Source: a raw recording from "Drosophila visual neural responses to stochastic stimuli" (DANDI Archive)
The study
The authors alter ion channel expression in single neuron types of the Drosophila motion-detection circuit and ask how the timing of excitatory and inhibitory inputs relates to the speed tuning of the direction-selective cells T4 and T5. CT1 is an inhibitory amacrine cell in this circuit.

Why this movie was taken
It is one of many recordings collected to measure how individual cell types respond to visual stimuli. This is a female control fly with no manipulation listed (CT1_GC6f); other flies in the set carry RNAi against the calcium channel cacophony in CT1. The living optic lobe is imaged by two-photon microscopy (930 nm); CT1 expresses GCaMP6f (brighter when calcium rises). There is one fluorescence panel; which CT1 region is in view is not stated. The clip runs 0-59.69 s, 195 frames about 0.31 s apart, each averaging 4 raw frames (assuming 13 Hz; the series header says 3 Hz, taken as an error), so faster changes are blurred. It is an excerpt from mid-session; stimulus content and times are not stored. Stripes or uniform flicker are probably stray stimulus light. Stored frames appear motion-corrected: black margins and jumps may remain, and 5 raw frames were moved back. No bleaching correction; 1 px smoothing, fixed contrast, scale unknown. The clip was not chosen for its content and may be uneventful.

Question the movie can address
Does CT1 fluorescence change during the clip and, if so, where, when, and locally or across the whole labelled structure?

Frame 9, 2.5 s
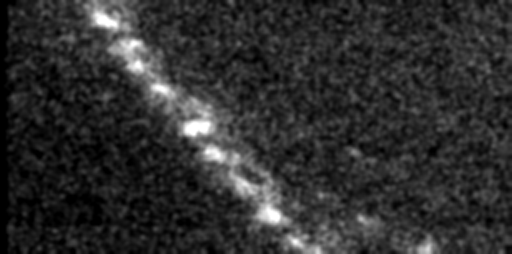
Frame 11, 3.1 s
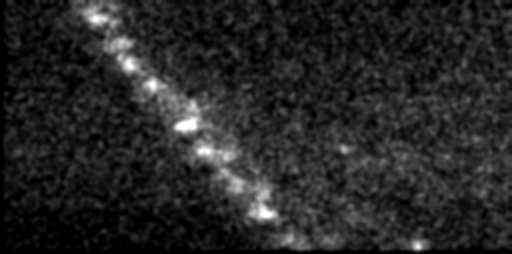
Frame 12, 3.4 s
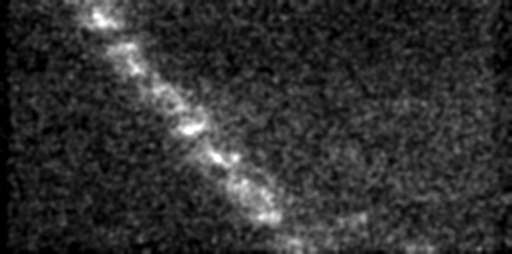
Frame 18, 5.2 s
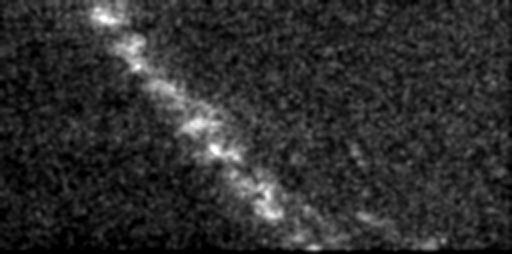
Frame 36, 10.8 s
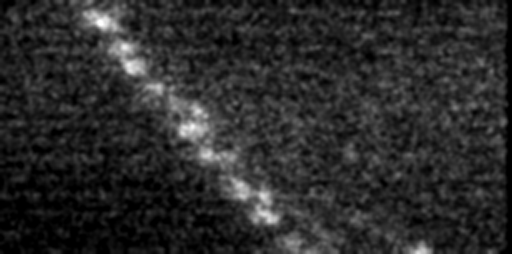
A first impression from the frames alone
Shared CT1 calcium rises lag flicker onset by about 1-2 s and outlast a simple onset response. Frames: the terminals brighten together in four of six flicker periods. They are high by about 2.5, 33.5, 43.1 and 52.3 s, roughly 1-2 s after flicker starts, and recede as the stripes return or soon after. The band's total signal rises with little change in width. Established: CT1 is driven by columnar inputs, and GCaMP6f responds within tenths of a second, so indicator delay alone should not account for 1-2 s. Inference: the delay could come from a later feature of the stochastic stimulus, slow build-up of terminal calcium, or an arousal or movement response that raises CT1 gain. Six periods are few, and depth movement is greater during flicker.

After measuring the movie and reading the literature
Uneven shared calcium rises without a fixed delay
In one fly's visual system, most endings of a large inhibitory neuron brighten together in four of six flicker periods, 0.9 to 2.1 seconds after flicker starts, but only one of five other flies shows rises of this delayed kind, and neither the cause nor a fixed delay could be established.

Three tests that would settle this cannot be run here: stimulus times, behaviour and a red reference for focus are missing.

CT1 is one inhibitory cell with a terminal in each visual column. In four of six flicker periods its terminals brighten together, 1.4- to 1.8-fold from trough to peak, with half-rise at 1.3, 2.1, 1.6 and 0.9 s; two periods show almost nothing. Twelve of fourteen terminals follow the mean of the others, including distant ones. Width is unchanged and the rises survive removal of in-plane movement, which explains 24% of the variance. Bright frames are, however, 8% less sharp in relative terms, so focus or blur may contribute.

Evidence for a lag is mixed. The flicker mean (p=0.14) and onset-aligned change (p=0.48) do not beat shifted data; variability does (p=0.022). Counting large rises delayed by 0.8-2.2 s gives four against 0.65 expected (p=0.031), with limits chosen after seeing the data. Decay differs between periods.

Stray light reports screen luminance. Two flies cut at one session position share it (r=0.69 at zero lag; shifted maximum 0.22), and a third and fourth match at the predicted offset, so I infer a frozen sequence. The other fly of the first pair responds most in periods 2 and 3, where this one is weak, and least in period 5. Their signals show no detectable match (r=0.09, p=0.34), but the test is weak, and another same-position pair does share a small signal (r=0.18, p=0.005). A linear luminance model predicts no held-out period, although it recovers an injected response of 25% of variance. A large linear response to slow luminance is therefore unlikely; fast, nonlinear or layer-specific drive remains open.

Delayed rises recur in 1 of 5 other movies, a knock-down fly, and in neither of two other controls. One control rises early, one shows nothing, and two knock-down flies dim.

I favour flicker-driven activity with a shared fly- or state-specific change whose timing varies (48%), ahead of ordinary stimulus encoding (28%) and movement or focus (15%). The cause is untested. Averaging four frames cannot create a 1-2 s rise but can hide its trigger, and a one-minute excerpt leaves six periods. The nearest paper opened reports local OFF-positive responses in CT1 lobula terminals; what is left is an uneven rise shared by terminals of one control fly. Walking raises GABAergic activity in most brain regions, which makes arousal possible, not shown. The source paper could not be opened.

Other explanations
1) Ordinary CT1 encoding of particular events in the sequence, differing by layer and receptive field (28%). For: other6 -8% (p below 0.01) and other2 +13% (p=0.011) in flicker; other5-other6 shared signal; published lobula terminals respond positively to OFF, negatively to ON. Against: no held-out prediction where a 25% share would be seen; mismatch with other2.
2) Movement or focus as sole cause (15%). For: x displacement rho -0.47, movement terms 24% of variance, lateral shift SD 3.13 versus 2.24 px, relative sharpness 8% lower in bright frames. Against: after in-plane regression periods 1, 4, 5, 6 average 287, 261, 273, 255 against 237 for stripes, though period 3 rises from 212 to 233, narrowing the contrast; width and map hold. Depth is untestable.
3) Fixed slow build-up after onset (6%). For: delayed rises in 4 of 6 periods, p=0.031 chosen afterwards. Against: absent in 2 of 6, lag varies twofold, other2 half-rises at +0.6 s.
4) Stray light (3%). Row-matched subtraction leaves the rises.

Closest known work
Nearest opened: PMC8371135 (passages): GCaMP6f in CT1 lobula layer 1 terminals; same cell and indicator; local OFF-positive, ON-negative responses about 5 degrees wide, cites strong compartmentalisation; octopamine agonist tested on Tm9. Differs: bars, no shared slow rise, CT1 not tested for state. Left as new: only the uneven rise common to 12 of 14 terminals in this clip. PMC10168698 (passages): walking raises activity of GABAergic neurons across most brain regions; differs: whole-brain light-field, not CT1, behaviour measured. PMC7485980 (passages): serotonin raises basal calcium in L2; different cell. PMC13211874 (passages): other inhibitory cells, C2 and C3, respond to flashes with a transient then a plateau; different cells. Openings only: PMC6395010 (global activity rises with walking), PMC3411070 and PMC3810598 (octopamine gain in wide-field neurons).

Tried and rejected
Luminance models, linear, absolute and rectified, lags 0-1.5 s: no held-out prediction; injection control run for the linear one only. Row-profile matching across flies uninformative (0.03). Lagged correlations of main with own and partner background within about 0.21. One sequence repeated each period: rejected, largest between-period correlation 0.48, most near zero. Stray light and in-plane motion as sole causes. Dark clipping: left background has a median 4.7%, maximum 32.5%, zero pixels. Averaging and excerpting: four-frame averaging blurs timing by about 0.3 s and mixes fast luminance, so it cannot create a 1-2 s rise but can hide its trigger; a 60 s excerpt gives only six periods, so the 4-of-6 pattern may be chance selection. The stored motion correction can leave jumps; 5 raw frames were moved back.

